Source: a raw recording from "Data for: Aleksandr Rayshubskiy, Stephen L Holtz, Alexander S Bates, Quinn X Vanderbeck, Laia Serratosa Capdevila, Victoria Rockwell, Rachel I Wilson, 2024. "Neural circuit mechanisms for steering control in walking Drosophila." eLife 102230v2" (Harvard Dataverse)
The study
The deposit holds 177 two-photon trials of the central complex in living Drosophila, inferred to be tethered on a ball, from four experimental and four control flies. Pump puffs (presumably ATP) were apparently meant to activate P-EN1 neurons through the ATP-gated channel P2X2 while E-PG compass neurons were imaged.

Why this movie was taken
It is one control trial, with P2X2 but no P-EN1 driver (inferred from the label). Top: green is channel 1, inferred GCaMP6f calcium signal in E-PG neurons (60D05); magenta is the red detector, source unknown. Bottom: green dF/F of the same field, black-red-yellow-white for 0 to 4.0, relative to each pixel's 20th percentile. 250 frames, 0.2420 s each, cover 0 to 60.5 s. Inferred puffs: 2.5, 8.3, 15.6, 23.7, 31.4, 37.9, 44.6, 51.0, 57.7 s; substance, dose and site are not recorded. Each frame averages 3 volumes of 16 planes (nominal step 5 µm), so depths overlap. Smoothed, no motion correction: brain movement can also change dF/F. Neuropil, orientation and scale are unknown; walking is not shown.

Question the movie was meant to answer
Without the P-EN1 driver, where and when does the green signal change, if at all, and is any change related to the pulse times?

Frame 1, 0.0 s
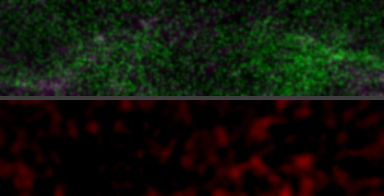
The E-PG neurons are the fly's compass cells. In other work, their dendrites tile the ring-like ellipsoid body and their axons reach the protocerebral bridge and gall. Local excitation and broad inhibition hold one bump of activity that tracks heading. P-EN1 neurons receive E-PG input in the bridge and project back to the ellipsoid body with an offset, so when the fly turns, the more active side pushes the bump around. ATP opening P2X2, a cation channel, should depolarise P-EN1 cells and displace the bump. This fly lacks the P-EN1 driver, so the puffs should recruit no P-EN1 cells. A time-locked E-PG change would point instead to leaky P2X2, native purine receptors, mechanical disturbance or behaviour, although fly taste neurons carrying P2X2 without a driver ignored ATP (PMC7237442).

Now, 2.5 s before the first inferred puff, the E-PG population is near its baseline. GCaMP6f outlines two broad, dim areas, one brighter, flanking a dark centre under one arched border. This is probably the ellipsoid body, cut off along the field's edge; sibling control flies show the ring more completely. A compass bump should then be single here, whereas the bridge would show two (PMC9477501). dF/F is low and patchy, so no bump can be identified.

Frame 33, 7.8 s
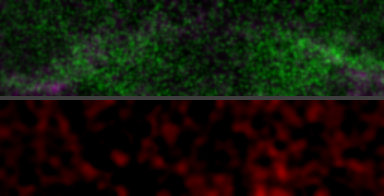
The E-PG population passes the first inferred puff, at 2.5 s, with at most a faint response. In both halves of the ring, dF/F stays as low and patchy after the puff as before. Along the part of the ring that meets the field's edge, from the midline toward the brighter half, GCaMP6f roughly doubles its small dF/F, from about 0.16 to 0.3, at 3.4 to 4.1 s and is back by 4.4 s. A rise of the same size at 6.1 to 6.8 s follows no puff, so the first cannot be told from spontaneous fluctuation. Nothing travels like a compass bump being pushed. The landmarks keep their places, so the puff caused no obvious brain movement.

This is what a fly without P2X2 in P-EN1 cells should do, although one puff of unconfirmed delivery is weak evidence, and a small bump shift could hide in the noise. The brighter half keeps a slightly higher dF/F, as it did before the puff. That probably reflects modest ongoing E-PG activity, or frames sitting above a baseline set at other times.

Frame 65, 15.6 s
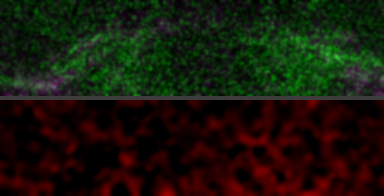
The second puff, at 8.3 s, is followed by the clearest change so far. E-PG processes in the part of the ring at the field's edge brighten from 8.7 s, from the midline into the area under the brighter half. Their dF/F climbs from about 0.15 to nearly 0.5 by 9.2 s, stays raised to 10.4 s and is back near 0.2 by 11.2 s.

That time course suits a brief rise in E-PG firing, perhaps from the fly's own turning, native purine receptors or leaky P2X2. Sideways brain movement explains it poorly: the landmarks shift no more at 9.0 s than in many quiet frames, and the red-detector signal at that edge hardly changes. Movement in depth cannot be excluded. If this is the ellipsoid body, the active strip could be the visible fringe of a weak compass bump lying mostly beyond the field. The two halves themselves do not light up, and no bump travels.

From 11.7 to 14.3 s the population stays close to its patchy baseline. One event after two puffs cannot show time-locking. The third puff is due at 15.6 s, too late to judge here.

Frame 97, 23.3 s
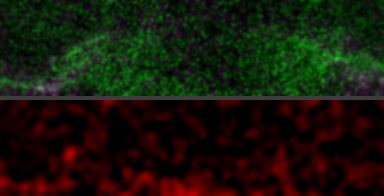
The E-PG population again shows only a small, local change after a puff, the third, at 15.6 s. The processes at the field's edge, from the midline toward the brighter half, rise to a dF/F of 0.4 to 0.5 at 16.5 to 17.3 s and fade by 18.0 s. They were already at about 0.33 just before the puff, so the gain is modest, and another rise at 20.2 to 20.4 s follows no puff. Alone, this hints at a weak puff-locked response.

The 23.3 s frame weakens that idea. The edge signal climbs again from 22.8 s, now from the midline toward the dimmer half, before the fourth inferred puff at 23.7 s. Unless the inferred times are off, this puff cannot be the cause. The landmarks move by no more than in quiet frames, so sideways brain movement is an unlikely source. Spontaneous E-PG activity in a part of the ring mostly beyond the field is more plausible, with movement in depth still possible.

Stronger patches over the brighter half at 20.7 s have dispersed by 22.1 s, within the usual flicker. No travelling compass bump is visible, as expected without P-EN1 drive.

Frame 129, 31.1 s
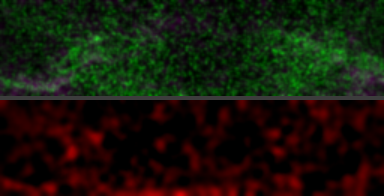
E-PG processes along the field's edge stay modestly active through the fourth puff, at 23.7 s. Their rise began before it, and dF/F then holds at roughly 0.3 to 0.45 until about 27 s before falling back. The strongest part lies at first from the midline toward the dimmer half, and by 26 s it is as strong toward the brighter half. This could be a weak compass bump wandering along a part of the ring that lies mostly outside the field, but the signal is too faint to be sure. Because it began first, the puff did not start it, though it could have helped to sustain it.

Within the two halves, brief patches over the brighter half at 26.0 and 28.4 s barely exceed the flicker.

The edge brightens again from 29.6 to 31.1 s, most strongly near the midline. That is about 6 s after the fourth puff and before the fifth, due at 31.4 s, so it needs no pulse. The landmarks shift by no more than usual in either episode, so sideways movement explains neither. Weak ongoing activity remains likeliest, with movement in depth or a dim baseline as alternatives.

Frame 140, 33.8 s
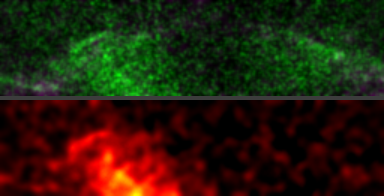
A compass bump appears to sweep into view. After the fifth puff, at 31.4 s, both halves of the ring stay near baseline while E-PG processes at the field's edge near the midline strengthen, from a dF/F of about 0.27 at 31.8 s to 0.54 at 33.3 s. The activity then moves on. At 33.5 s it reaches the edge under the dimmer half, and by 33.8 s GCaMP6f brightens across most of that half, strongest at the edge, while the midline part fades. A neurite along its outer border lights up with it.

Activity leaving one stretch of the ring as it fills the next is what a bump of E-PG activity does in the ellipsoid body when a fly turns. The landmarks barely move, so drift does not explain it. The brighter half does not join in, which fits a single bump. Here P-EN1 cells were not activated artificially, so the fly's own turning, through its normal P-EN drive, is a likely cause, though walking is unseen.

The main rise comes about 2 s after the puff, slow for direct P2X2 gating. An indirect effect remains possible, as does spontaneous activity, since the edge brightened before earlier puffs too.

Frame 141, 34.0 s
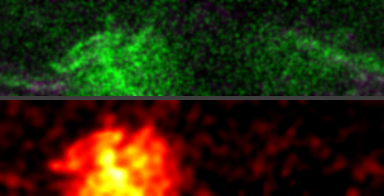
The E-PG bump is still arriving and building. In one 0.24 s frame, mean dF/F across the core of this half roughly doubles, and its brightest part nears the top of the scale. The rise also fills the outer rim and the midline-facing part, which barely responded at 33.8 s. Such a fast climb suits synchronous E-PG firing, with calcium entering many processes together, although a dim baseline exaggerates its size.

As this half fills, the edge near the midline drops back to baseline. The signal has therefore left the part of the ring it occupied about 0.7 s earlier, which fits a compass bump moving between neighbouring wedges better than the whole ring switching on. The opposite half stays near baseline, as it should if the ring holds one bump. The landmarks have shifted by only a pixel or two, far too little to create so broad a rise, although some tissue may be coming into focus.

The delay of over 2 s after the fifth puff still leaves the trigger open.

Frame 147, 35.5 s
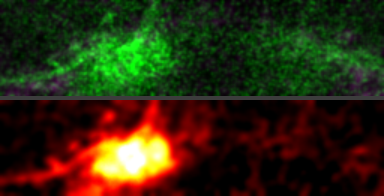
The E-PG bump sustains its activity and tightens. GCaMP6f dF/F in the core keeps climbing for about 1.5 s and ends at the top of its scale. GCaMP6f would probably have begun to fade after one brief burst, so continued firing fits better.

The bump also settles deeper into this half. Processes at the field's edge and outer rim weaken while a compact core brightens toward the midline, and the active area shrinks by about a fifth. The landmarks on both sides jump together by 3 to 4 pixels away from the edge at 34.3 to 35.0 s, so a real brain movement contributes to the first part of this shift. They have mostly returned by 35.2 s while the core keeps moving toward the midline, so activity is probably passing to neighbouring E-PG dendrites as well. The remaining patch covers one part of the ring, as expected for a single ellipsoid-body bump, which in other work is about 100 degrees wide (PMC5440168).

A strand joining the core becomes clearer, probably a neurite of the active cells. The opposite half stays near baseline. No new puff falls in this interval, so continued firing needs no fresh pulse.

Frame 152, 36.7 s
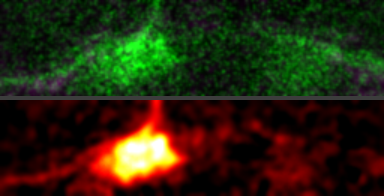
The E-PG bump peaks and then begins to fall. GCaMP6f dF/F saturates the display across most of the core from 35.7 to 36.4 s, implying that firing is sustained, though the clipped scale hides any change at the top. By 36.7 s the core has dimmed and its outer flank has retreated, leaving the strongest signal nearer the midline. GCaMP6f can decay over a few hundred milliseconds, so a drop this quick suits easing E-PG firing.

The centre of activity has kept creeping toward the midline since 35.5 s while the landmarks stay nearly still. A bump sliding onto neighbouring E-PG dendrites fits, although little new territory lights up ahead of it, so uneven decay could contribute. The outer neurite fades while the strand joining the core persists, as expected if they belong to different cells and activity is passing from one set to the other. Movement in depth remains possible.

The opposite half brightens faintly by 36.7 s, only just beyond its usual flicker. The decline begins before the sixth puff, due at 37.9 s, so that puff did not cause it.

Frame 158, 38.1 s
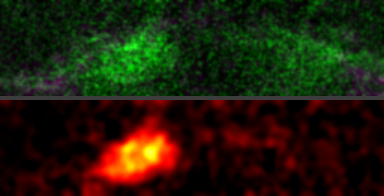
The E-PG bump is winding down where it stands. GCaMP6f dF/F falls from the top of its scale at 36.9 s to intermediate values by 37.4 s, recovers slightly at 37.7 to 37.9 s, then drops again. The fall over more than a second is slower than GCaMP6f would probably show if firing stopped abruptly, so activity is more likely tapering, although calcium clearance could also slow it.

The active patch keeps its place while its flanks and connecting strand fade, so the slide toward the midline has stopped. As it weakens, the opposite half of the ring rises briefly, to about 0.3 dF/F at 36.9 to 37.2 s, nearly double its usual level, and is back by 37.9 s. In this compass network, broad inhibition from an active bump should restrain the rest of the ring, so release from that inhibition is one possible reason. The rise is small, and movement in depth could contribute.

The sixth puff, at 37.9 s, arrives with the decline well underway. The single later frame continues downward, too early to rule out a response.

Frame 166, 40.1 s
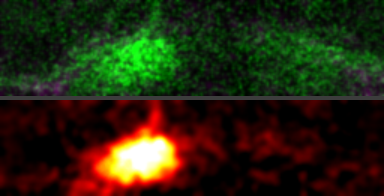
The E-PG bump weakens to a lull, the other half of the ring stirs, and then the same cells fire strongly again. GCaMP6f dF/F in the core falls to about 1.3 by 38.4 s and stays low until 39.4 s. During exactly that lull, the opposite half rises diffusely to about 0.36 at 38.9 s, twice its usual level, with no matching change in the red detector or the landmarks. As the core climbs back to the top of its scale within about half a second, by 40.1 s, the opposite half sinks again. Such a see-saw suits a compass ring in which distant parts compete through broad inhibition, though one episode does not prove it.

The strand joining the core brightens with it, as expected if it is a neurite of the same cells. Reignition in place suggests renewed drive rather than a travelling bump. In other work, faster forward walking raised bump amplitude in control flies (PMC5440168); walking is not shown here.

This rise starts 1.5 to 1.9 s after the sixth puff, close to the delay after the fifth. A slow, indirect puff effect is possible, but the first four puffs evoked nothing comparable, so coincidence remains plausible.

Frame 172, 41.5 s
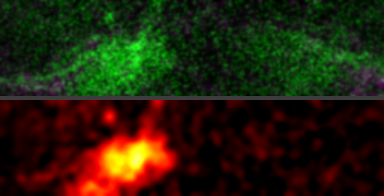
The second E-PG surge is already easing, after a shorter peak than the first. GCaMP6f dF/F leaves the top of its scale step by step from 40.3 s and is at high-to-intermediate values by 41.5 s. A decline spread over more than a second suggests firing is tapering rather than stopping outright, as at 38.1 s, though slow calcium clearance could add to it.

The fall is uneven. The midline-facing flank weakens first, while processes at the field's edge, toward the outer side, become and stay brighter. The centre of activity moves outward by far more than the landmarks do, reversing the shift seen at 35.5 to 36.7 s. A neurite spot on the outer side lights as the midline strand weakens, so the active cells are probably changing: the compass bump slides back over neighbouring E-PG dendrites. A change in depth could still contribute.

The opposite half of the ring settles to about 0.1 dF/F, below its level in the first half-minute. No new puff falls here, so this easing needs no pulse; the sixth puff's role in the surge remains unresolved.

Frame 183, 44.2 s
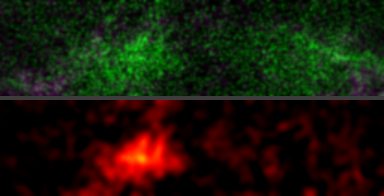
The E-PG bump runs down from its second surge, but not evenly. GCaMP6f dF/F holds at a high-to-intermediate level through 42.5 s, drops fastest by 43.2 s, then eases slowly and is still above baseline at 44.2 s. Firing probably persists at a reduced rate, because calcium left over from one brief burst should have cleared further by now, though slow calcium handling could prolong the tail.

The processes at the field's edge brighten at 42.0 s, fade by 43.2 s, return weakly at 43.7 s and fade again, while the active patch sits alternately nearer the outer side and nearer the midline. These swings are several times larger than the accompanying landmark shifts, so sideways brain movement does not explain them. They fit a weakening compass bump rocking between neighbouring wedges, as small turns would make it do, although noise and changes in depth become more important as the signal fades.

The opposite half stays low. The seventh puff, at 44.6 s, will therefore meet cells that are still partly active, making any response harder to judge.

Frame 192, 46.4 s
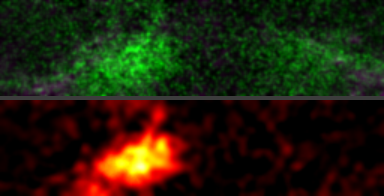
The E-PG bump strengthens a third time, again in place. After the seventh puff, at 44.6 s, GCaMP6f dF/F changes no more than its usual flicker and sits at a moderate level at 45.2 s. It starts to recover at 45.7 s and climbs by 46.2 to 46.4 s to high values across the core, though short of the saturation seen in the first two surges. At 46.4 s the strand joining the core brightens too, and the hottest spots shift within the patch. The opposite half of the ring stays low.

The main climb comes 1.1 to 1.6 s after the puff. Three surges after three consecutive puffs make coincidence less comfortable, and a slow indirect effect through leaky P2X2, native receptors or puff-evoked walking is plausible. However, the delay shortens each time, and the surges recur about every 6 s, close to the puff spacing. Spontaneous fluctuation on a similar timescale could therefore mimic locking, and the first four puffs remain unanswered.

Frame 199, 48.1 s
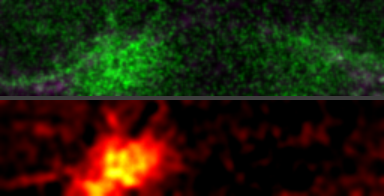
The third E-PG surge peaks and breaks quickly. GCaMP6f dF/F holds at 46.7 s, floods the core to the top of its scale by 47.1 s, and has lost much of that by 47.6 s. A drop this quick fits a short burst ending, since GCaMP6f can decay over a few hundred milliseconds. The high-to-intermediate signal that remains suggests firing continues underneath.

As the burst fades, the midline-facing flank and its joining strand weaken while activity shifts toward the outer side and field's edge, as after the second surge. The landmarks move only slightly, and sideways in the opposite direction, so brain drift does not explain this. An outer neurite and the small spot light up as the midline strand fades, so activity is probably passing to neighbouring E-PG cells, a small step of the compass bump. Refocusing in depth remains possible. The opposite half stays low.

The peak falls about 2.5 s after the seventh puff, against roughly 2 s after the sixth, so the shortening delay noted at 46.4 s holds only for onsets. Puff-locking remains unresolved.

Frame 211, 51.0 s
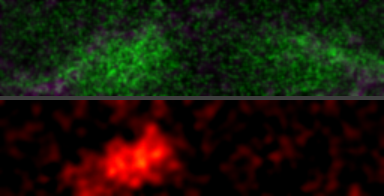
The E-PG bump runs down from its third surge over about 3 s, in steps rather than smoothly. GCaMP6f dF/F stays high to intermediate through 48.6 s, falls to moderate levels by 49.6 s, partly recovers at 50.1 to 50.5 s, then drops to moderate again at 51.0 s. Continued firing at a varying rate would explain this better than passive calcium clearance alone. The small recovery comes more than 5 s after the seventh puff and before the eighth, so if real, it needs no fresh pulse; refocusing could also produce it.

The active patch rocks along the ring as it fades. Its midline-facing flank is stronger at 48.4 to 48.6 s, the outer side and field's edge lead again at 49.1 s, and by 51.0 s the signal is back nearer the midline. The landmarks jump briefly at 48.6 to 48.8 s, so movement contributes there, but they do not follow the later swings. The opposite half stays low.

The eighth puff, at 51.0 s, arrives with these cells still partly active, so its effect cannot yet be judged.

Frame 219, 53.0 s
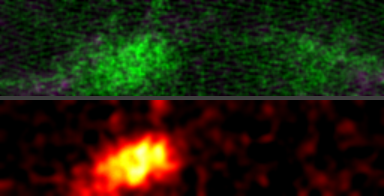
The E-PG bump strengthens a fourth time in the same place, but more weakly than before. GCaMP6f dF/F rises modestly at 51.3 s and falls back by 51.5 s, too close to the earlier fluctuations to count as a prompt puff response. The sustained climb follows, reaching high-to-intermediate values by 52.2 s and high values across the core by 53.0 s, without the saturation of the first three surges. The joining strand appears intermittently, so small depth changes may contribute, but the core strengthens in place and no bump travels. The opposite half of the ring stays low.

Four surges now follow four consecutive puffs, which favours a slow, indirect puff effect, perhaps through puff-evoked walking or native receptors. Yet the climb begins only about 0.8 to 1.2 s after the eighth puff, continuing the shortening delay. Surge onsets recur about every 6.2 s, against roughly 6.5 s for these puffs, so a self-paced rhythm, in the fly's walking or its compass network, remains a rival. Four cycles and coarse onset estimates cannot separate the two.

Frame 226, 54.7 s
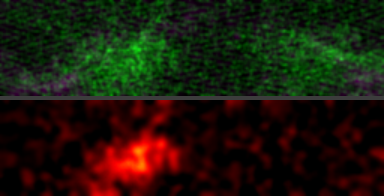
The E-PG bump holds its fourth surge for about 1.2 s, then loses activity abruptly. GCaMP6f dF/F stays at high values in the core through 54.2 s, with only scattered points at the top of its scale. A dip at 53.5 s reverses by 53.9 s, so it could be a brief lapse in firing, slight refocusing or noise. The signal then falls to moderate levels by 54.7 s. A drop this fast is close to what GCaMP6f could show if firing largely stopped, unlike the drawn-out taper after the second surge. A depth change may exaggerate the loss.

The whole patch dims where it stands while the opposite half of the ring stays low, so the bump has weakened rather than moved on to another visible wedge. In the ellipsoid body, that means a loss of drive or gain without a change of represented heading. The decline starts about 3 s before the ninth puff. This peak comes roughly 2 to 3 s after the eighth puff, much like the previous two but earlier than after the fifth. That fits a slow puff-linked effect without excluding a self-paced rhythm.

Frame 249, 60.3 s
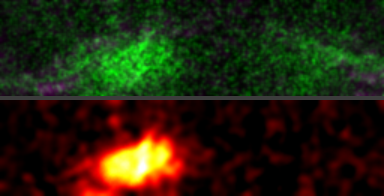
The E-PG bump strengthens a fifth time, in the same place and after the fifth consecutive puff. GCaMP6f dF/F first recovers to intermediate values at 55.2 to 55.6 s, so firing had not largely stopped at 54.7 s. As it runs down, activity shifts toward the outer side at about 56 s without matching landmark movement, probably a small step of the bump along the ring. The signal reaches its lowest level since the first surge, about 0.8, at 57.6 s.

After the ninth puff, at 57.7 s, it rises in two stages. It is back near 1.3 at 58.3 s and creeps to about 1.8 at 59.3 s, no higher than earlier between-peak recoveries. It pauses until 60.0 s, then jumps to about 2.8 at 60.3 s. The core fills in place while the opposite half stays low.

The steep climb therefore starts about 2.3 s after the puff, like the delay after the fifth, so the shortening of onset delays does not continue. That could suit a slow, indirect puff effect, but a spread of roughly 1 to 2.4 s across five puffs is loose. The four early puffs without a comparable response, and the unrecorded behaviour, leave causation unproven.

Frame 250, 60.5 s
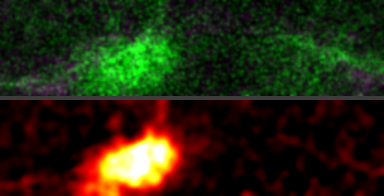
The E-PG bump is still strengthening as the recording ends, so the fifth surge has no visible peak or decay. In one 0.24 s step, GCaMP6f dF/F saturates the display across much of the core, including the midline-facing lobe, and strengthens at the field's edge. The core brightens in place, which suggests continued firing. The joining strand also reappears, as it would if it belongs to the same cells, although slight landmark shifts mean refocusing may add to the rise. The opposite half of the ring stays low.

Overall, strong E-PG activity occurs here without P-EN1 drive. It enters one half of the ring from the field's edge at about 33 s and then stays there, as a single compass bump would when the fly turns and then holds roughly one heading, with strength varying perhaps with walking. Five surges follow the last five puffs by roughly 1 to 2.4 s, but the first four puffs evoke nothing comparable, and the surges tend to decline before the next puff. Puff-locking is suggestive but unproven, so similar surges in experimental flies could not by themselves be credited to P-EN1 activation.

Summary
E-PG neurons are compass cells. In other work, local excitation and broad inhibition maintain an activity bump that tracks heading, and P-EN1 cells shift it during turns. Here, puffs should recruit no P-EN1 cells. The field most likely shows part of the ring-shaped ellipsoid body, where one bump is expected, rather than the bridge, where there would be two (PMC9477501).

For the first 32 s, both halves of the ring stayed near baseline. Processes at the field's edge fluctuated weakly (peaks near 3.5, 6.3, 9.2, 17.3, 24 and 30 s) without matching landmark movement. From 32 to 33.3 s the edge near the midline strengthened, and at 33.5 to 34.0 s the activity moved into the initially dimmer half as the midline part fell to baseline. This looks like a bump travelling along the ring. It tightened, saturated the display from 35.7 to 36.4 s and fell to about 1.3 dF/F by 38.4 s. Further surges peaked near 40, 47 and, more weakly, 53 to 54 s, and a fifth was still rising at 60.5 s. Between surges the bump remained above baseline and rocked between neighbouring wedges by more than the landmarks moved. The opposite half rose slightly only when the bump first weakened (37.0 and 38.9 s). Changes in depth cannot be excluded.

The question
The movie answers where and when clearly. Without the P-EN1 driver, strong green changes occur in one half of the ring, only after about 33 s (33.8, 40.1, 47.1, 53.0 and 60.5 s, against baseline at 0.0 s). Puff-locking is not established. The four early puffs evoke nothing comparable. Each of the last five is followed by a surge, with main climbs about 1 to 2.4 s later, but the surges recur at nearly the puff interval, and shifting the late puff times shows that such alignment is not unusual. The edge was also slightly higher in the 2 s after each of the first five puffs, a weak effect noticed afterwards that needs independent data. In three trials of another control fly, strong surges came with no consistent relation to puffs, while one experimental fly responded within about 1 s. Spontaneous bump dynamics, perhaps tied to walking, are therefore the simplest reading. A slow indirect puff effect remains possible. Leaky P2X2 or native receptors are less attractive, since taste neurons carrying P2X2 without a driver ignored ATP (PMC7237442), though brain neurons could differ.

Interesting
First, the bump enters along the ring with no artificial P-EN1 drive. I am fairly confident of the movement. A turn by the fly is the likely cause, but behaviour is unseen. Aligning calcium with ball motion, and imaging the whole ring, would test this.

Second, the compass goes from near-silence to recurrent surging. The bump may have lain mostly beyond the field before 33 s, or the fly may have begun to walk; faster walking raised bump amplitude in other control flies (PMC5440168). The switch is clear, its explanation a guess. Irregular puffs, vehicle puffs and no-puff trials would separate these from puff effects.

Third, the opposite half held a steady dF/F for 29 s, briefly doubled when the bump weakened at 38.9 s, and settled lower from about 41 s. Steady bleaching would not do this, so inhibition from the bump, or the bump having left, is plausible; my confidence is moderate to low because depth changes could contribute. Motion-corrected single planes, then silencing candidate inhibitory neurons, would test it.

